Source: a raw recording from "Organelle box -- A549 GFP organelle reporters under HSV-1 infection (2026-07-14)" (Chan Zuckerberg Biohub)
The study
Live A549 human lung adenocarcinoma cells, each well carrying one GFP-tagged organelle marker, are left uninfected or given mCherry-tagged herpes simplex virus 1 (HSV-1) at MOI 3 and imaged on a spinning-disk confocal every 3 h.

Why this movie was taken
It is one of 32 virus-treated fields (wells C5, D5) filmed with this marker, beside 18 uninfected fields (wells A5, B5), and was not chosen for what it shows. This field is in well C5. Top left: GFP-tagged PNPLA2, a marker for lipid droplets, as a maximum projection that may not span the whole cell depth. Top right: label-free phase, one plane. Bottom left: the virus's mCherry, which fills infected cells, one plane. Bottom right: Hoechst (DNA), one plane. There are only 6 frames, at 0, 3, 6, 9, 12 and 15 h after virus was added, so cells can move, divide or detach unseen between frames. Scale 0.351 µm per pixel. Fluorescence is reduced in size and shown at fixed contrast with gamma 0.7; the brightest parts can saturate. No correction for bleaching, drift or focus was added.

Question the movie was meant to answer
Do the GFP-PNPLA2 signal, cell shape, nuclear DNA stain and viral mCherry change over 15 h after virus is added, and if so when and in which cells?

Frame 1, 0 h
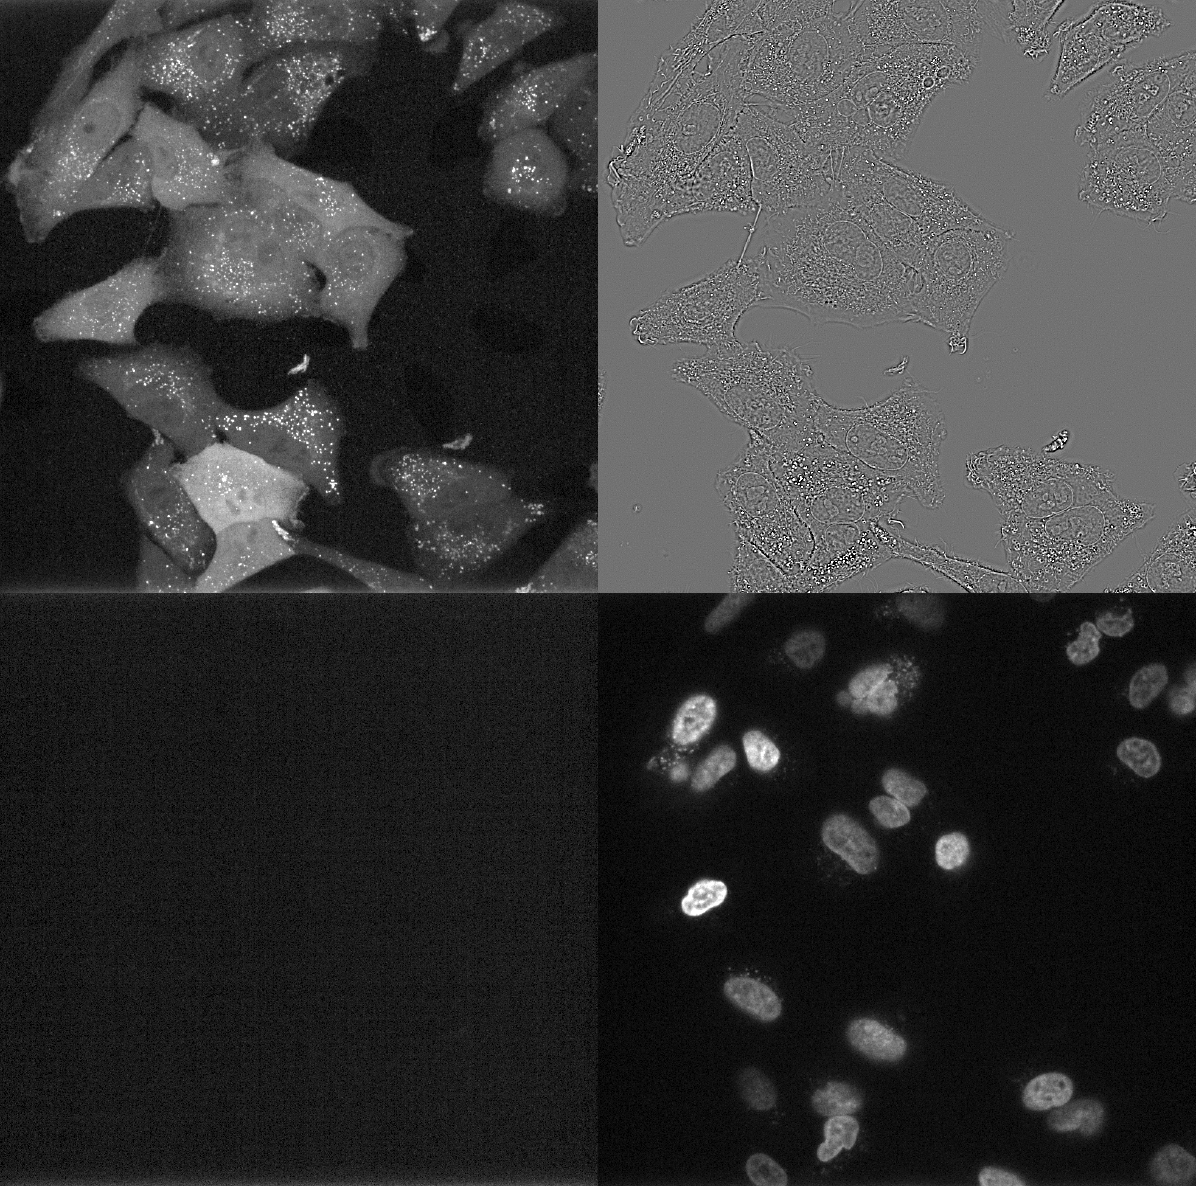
These A549 cells store neutral lipid in droplets, and PNPLA2 (adipose triglyceride lipase, ATGL) performs the first step in releasing fatty acids from that triglyceride. In other work the lipase moves between cytosol and droplet surfaces, so GFP-PNPLA2 can report both droplet location and how much lipase is bound there, though not lipid content or lipolysis directly. HSV-1 delivers its genome to the nucleus, takes over transcription and builds replication compartments that displace host chromatin. The experiment asks whether that takeover also alters droplets, and mCherry, made only once viral genes are expressed, should show which cells are affected.

At 0 h no cell shows mCherry above background, as expected before viral expression; this cannot tell us which cells virus has reached. The cells are flat and spread in contacting patches, with prominent nucleoli in phase and mostly oval, textured Hoechst-stained nuclei; one upper cell has a lobed nucleus already. GFP-PNPLA2 marks scattered puncta, probably droplets, over a diffuse pool. The balance varies: one lower cell is filled with diffuse signal and has few distinct puncta, while its neighbour is dim but studded with them. This probably reflects differing expression and lipid stores, so each cell is best compared with itself later.

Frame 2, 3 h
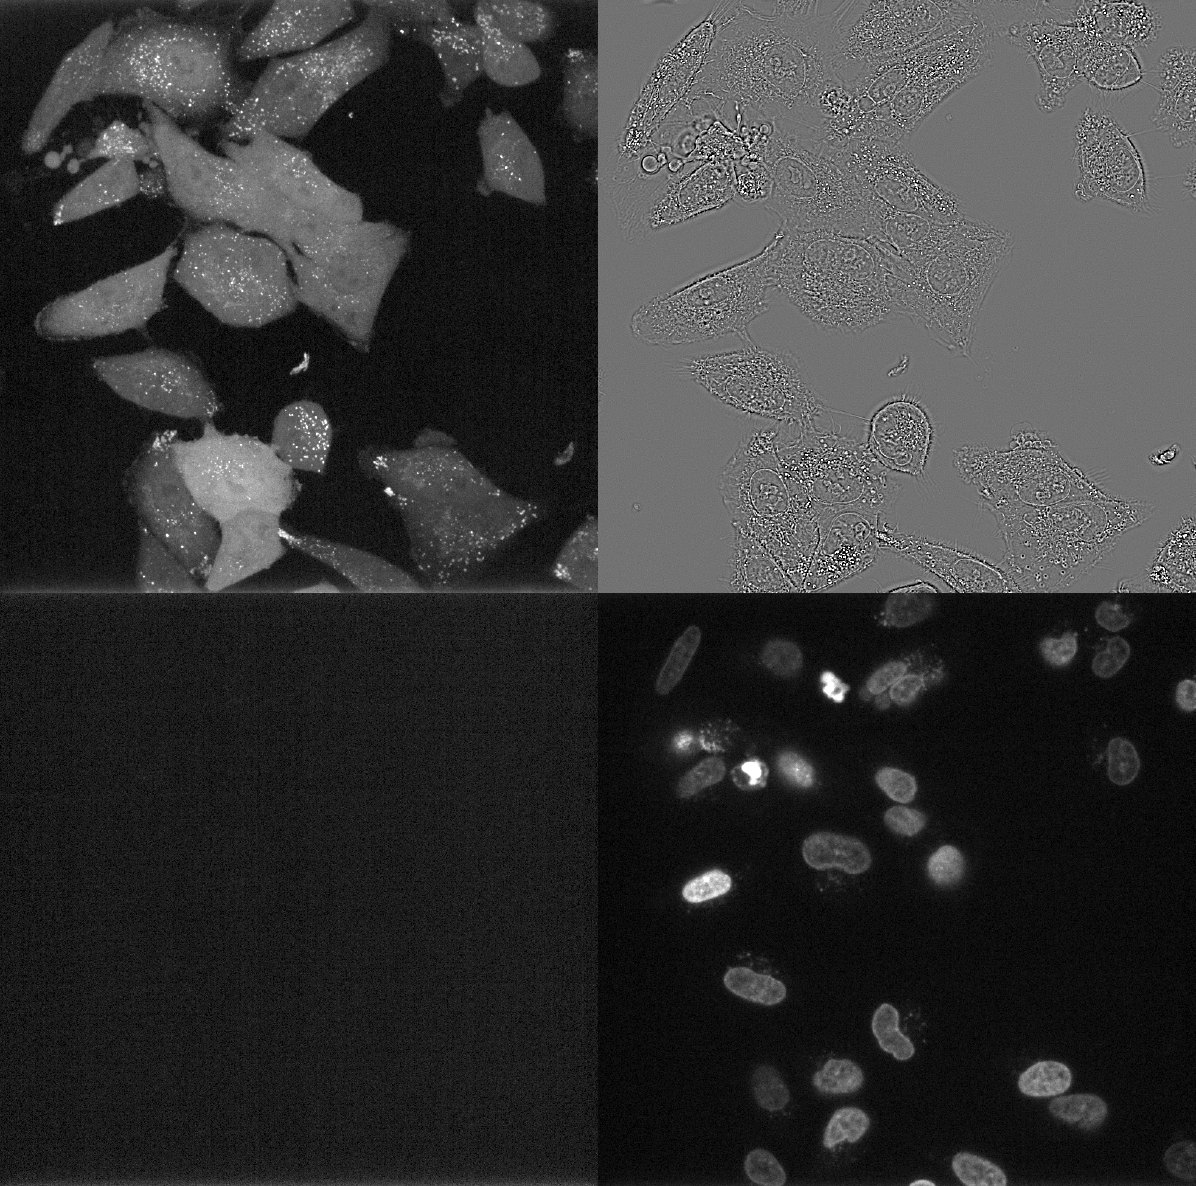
The cells are changing shape before any viral reporter appears: mCherry is still at background, so none can be called infected or uninfected. Several have pulled in their margins. The droplet-studded lower cell has gone from spread to compact, leaving thin retraction fibres, and its oval nucleus is now kidney-shaped. Early infection, or stress or ordinary motility, could loosen adhesion this way.

At the upper left one cell blebs heavily, and two very bright, condensed DNA masses have appeared in the upper field, consistent with death. Without mCherry, this cannot be attributed to virus. Several surviving nuclei show a sharper DNA rim, perhaps early chromatin rearrangement, though a focus shift in this single plane could do the same.

GFP-PNPLA2 puncta look fewer or dimmer over the diffuse pool in several central cells, but persist elsewhere; the rounded cell keeps its bright puncta, now crowded together. The "lobed nucleus" noted earlier now resolves into two abutting nuclei with smaller DNA bodies.

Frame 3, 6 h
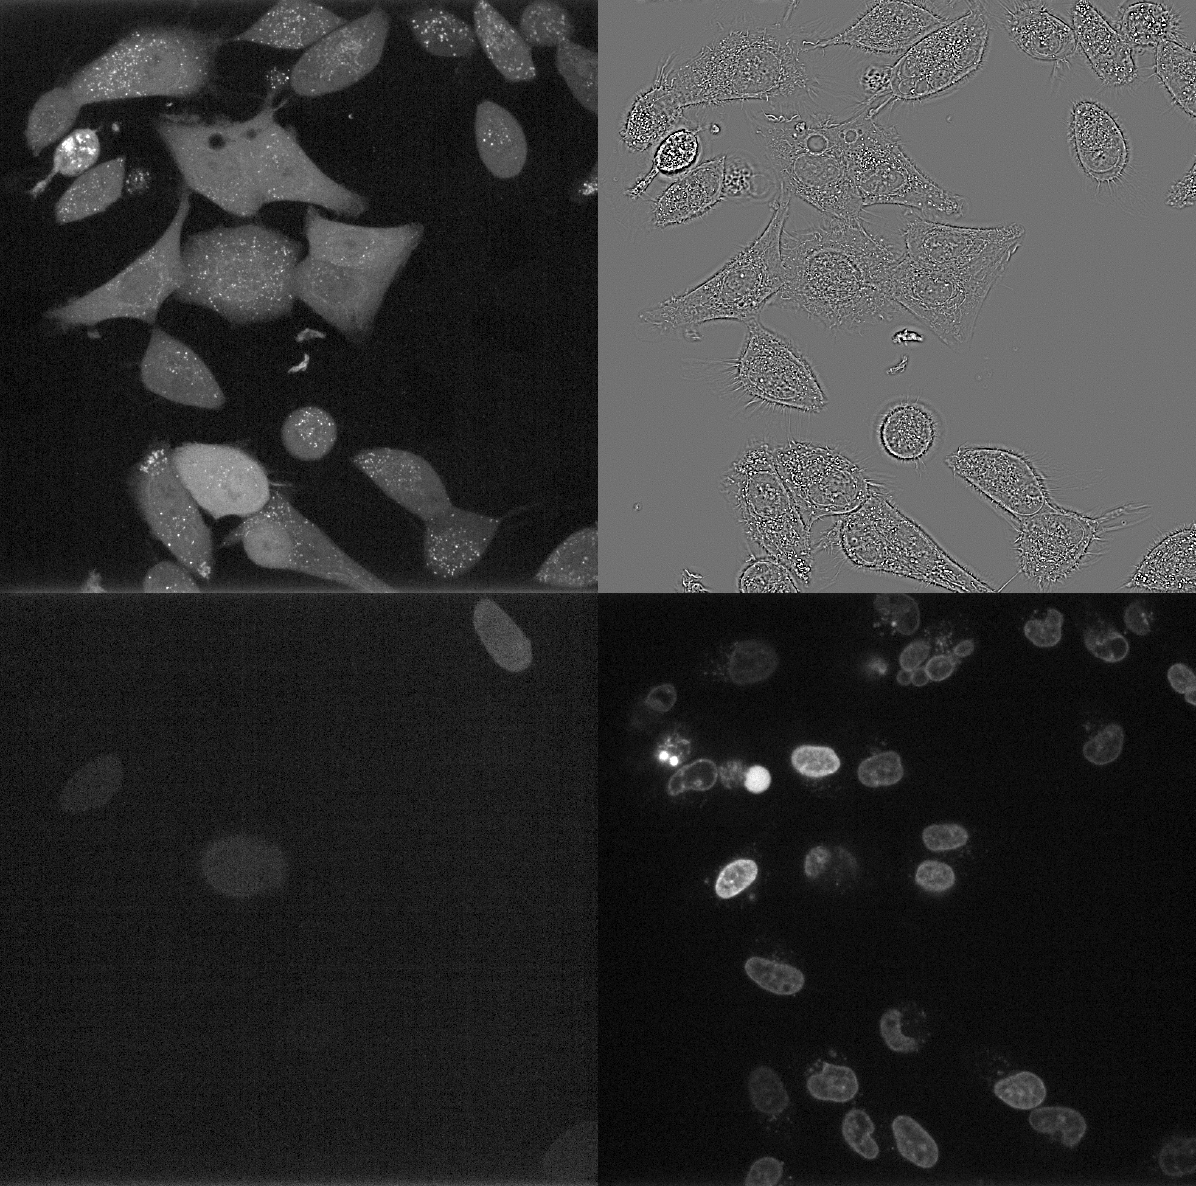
Viral gene expression has become detectable: mCherry fills the spindle-shaped cell near the upper right most strongly, with weaker signal in the central cell, a small cell at the left and one at the lower-right edge. The rest may be uninfected or not yet expressing enough reporter.

In the first three of these cells, Hoechst now shows a hollowed or patchy nucleus, with DNA pushed to the rim or one side. This fits viral replication compartments displacing host chromatin. The lower cell that was compacting is now spherical and has a DNA crescent around a dark area, yet its mCherry is barely above background. It is probably infected, and its earlier kidney shape may have been the start of this; the crescent does not look mitotic.

Retraction is spreading, including among mCherry-negative cells: the broad lower-right pair is now two compact cells. The blebbing cell has collapsed into a small remnant with condensed DNA.

The central mCherry-positive cell keeps many fine GFP-PNPLA2 puncta, so early expression has not cleared them. The bright diffuse cell shows fewer puncta without mCherry, so puncta loss does not track the reporter.

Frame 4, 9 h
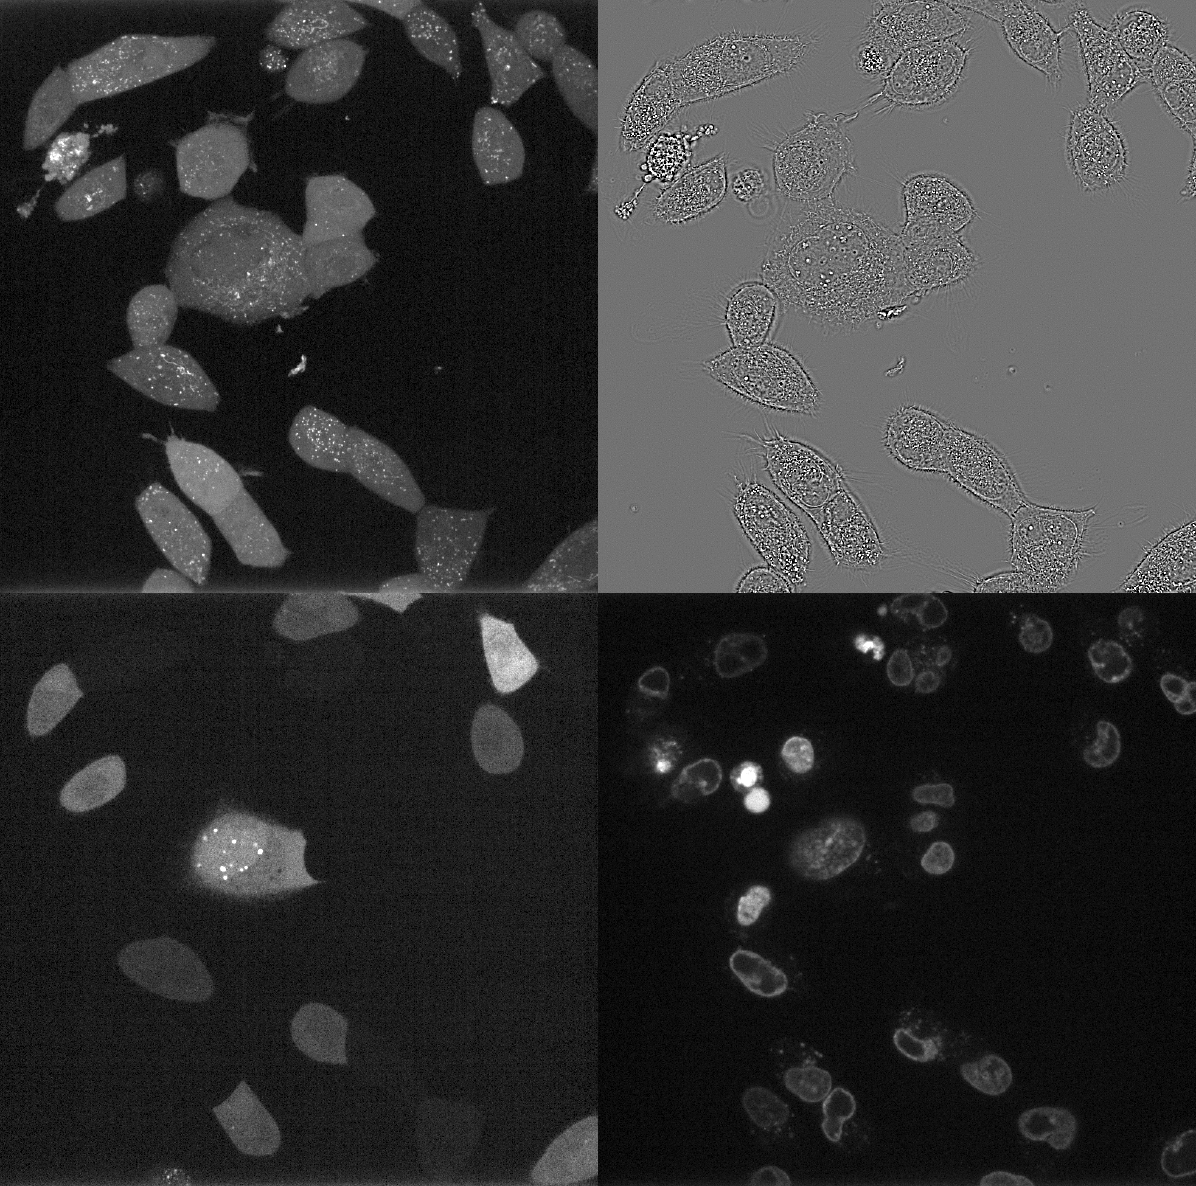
Viral gene expression has gone from four clearly mCherry-positive cells to about a dozen, with widely differing levels that suggest staggered onset. The formerly spherical lower cell, now attached at the top of the lower-right chain, is clearly positive, supporting the earlier inference from its DNA crescent. The tapered cell below the centre gained mCherry as its textured nucleus hollowed to a thin DNA rim, consistent with expanding replication compartments.

The central cell has gone further: its nucleus is larger, with patchy DNA, and holds about a dozen bright mCherry foci. The foci sit on refractile bodies in phase, so they are dense structures, perhaps sites where a tagged viral protein collects, but the tag's fusion partner is not given. A cell cut by the bottom edge has foci too.

mCherry-negative neighbours around the central cell have also contracted, so rounding still is not confined to reporter-positive cells. The condensed DNA near the top belongs to the small granular remnant already dead at 3 h, now back in focus, so it is not a new death.

GFP-PNPLA2 puncta persist in positive cells and look brighter against the cytosol in the tapered one. The bright, diffuse lower cell, still mCherry-negative, has a dimmer diffuse pool without a clear return of puncta. No uniform viral effect on droplets is evident.

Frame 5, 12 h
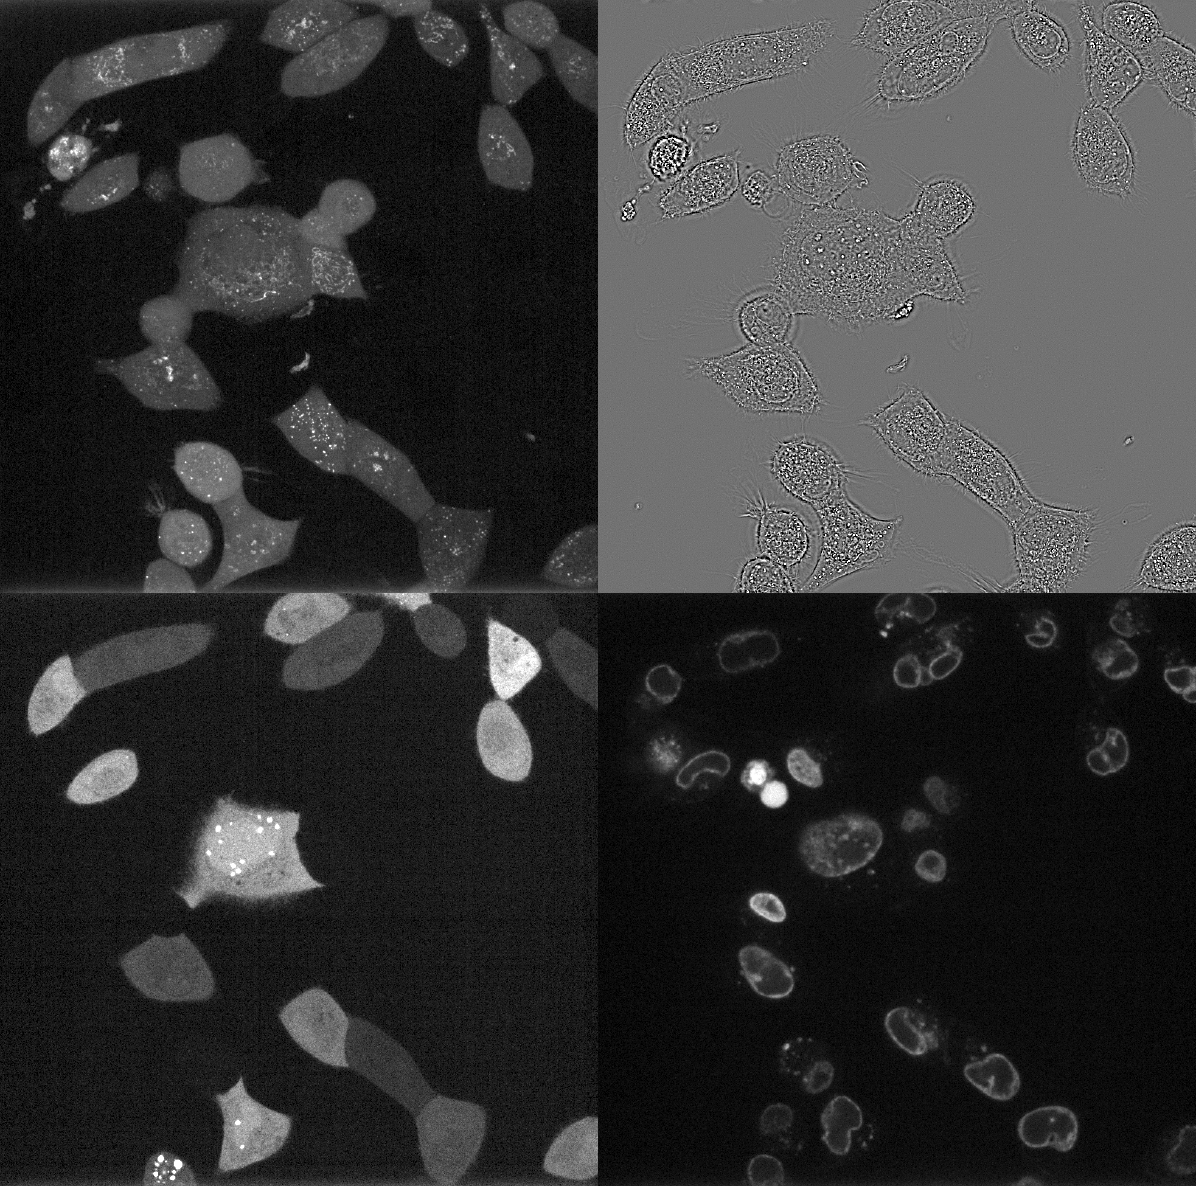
Viral gene expression is now advancing in most cells: those already positive have brightened, and mCherry has risen in the long upper-left cell and the middle cell of the lower-right chain, which were barely above background. Their nuclei have hollowed toward a DNA rim, consistent with replication compartments expanding. In the compact cell at the lower left of the central one, DNA is thinning at the middle while mCherry is still undetectable, so nuclear change can come first. mCherry foci persist in the central cell, are very bright in the cell at the bottom edge, and appear in the angular cell near the bottom, whose nucleus is a DNA rim. Foci therefore do not require the central cell's patchy chromatin.

Lipase-bearing structures are reorganising. In the tapered cell and the middle chain cell, most of the punctate GFP-PNPLA2 signal has gathered into a few coarse clumps. Droplet transport, clustering or fusion could do this, as could altered lipase binding; viral causation is unproven. The small cell right of centre, at most faintly mCherry-positive, has changed from nearly smooth to filled with a bright lipase mesh, perhaps on endoplasmic reticulum or crowded droplets.

Rounding does not follow mCherry level: two lower cells have rounded, one negative and the other barely above background, while the formerly spherical positive cell has spread further. The negative cell above the centre keeps a filled nucleus. The dead remnant near the top has left its place, probably detached.

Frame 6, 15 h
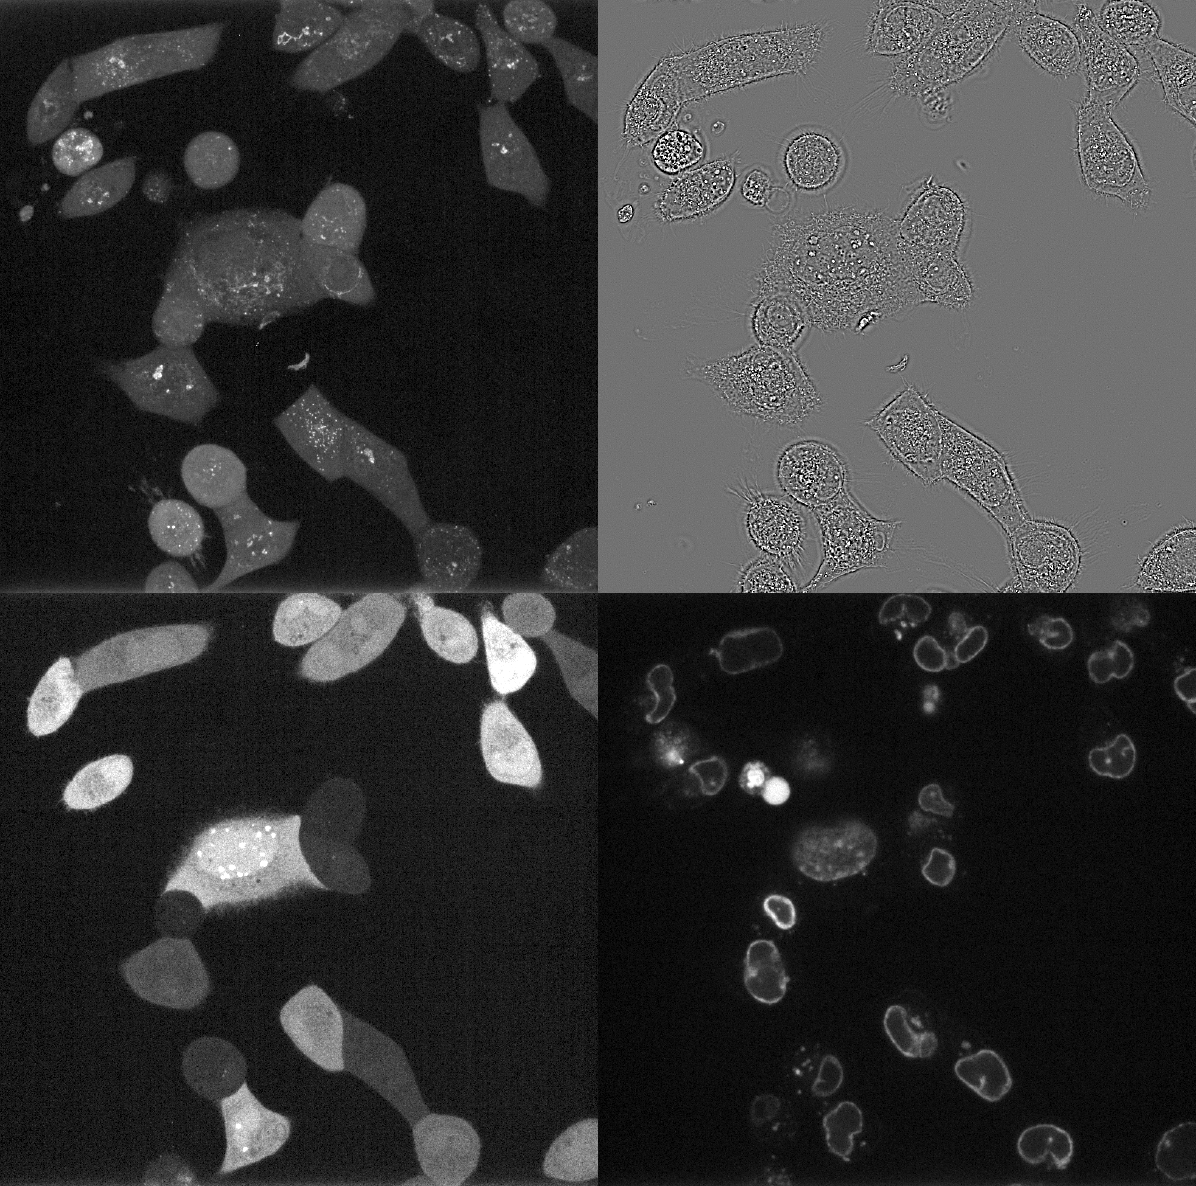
Viral gene expression is reaching the late starters. Weak mCherry now fills the compact cells flanking the central one and becomes clear in one of the two rounded lower cells, while most upper cells brighten further. In the lower-left neighbour and the cell right of centre, small nuclei whose DNA was already thinning at 12 h are now clear DNA rims, consistent with replication compartments opening before the reporter is detectable. These cells contracted hours earlier; since uninfected fields keep spreading over the same period, that rounding was probably an effect of virus exposure preceding detectable reporter. The other rounded lower cell remains negative. The negative cell above the centre is now spherical, its DNA blurred, probably because rounding lifted the nucleus out of plane.

The central cell adds more mCherry foci, now about 18, within an enlarged nucleus whose DNA stays patchy. The cell at the bottom edge has instead lost its bright foci and most of its mCherry, and its DNA rim is no longer resolved; it may have lysed or lifted out of the plane.

GFP-PNPLA2 is in fewer, larger clumps in the tapered cell and the middle cell of the lower-right chain, but that chain's upper cell keeps scattered puncta despite stronger mCherry. The small cell right of centre has exchanged its lipase mesh for a thin perinuclear ring. Thinning of puncta overall cannot be assigned to virus, because puncta per cell area fall about as much in uninfected fields.

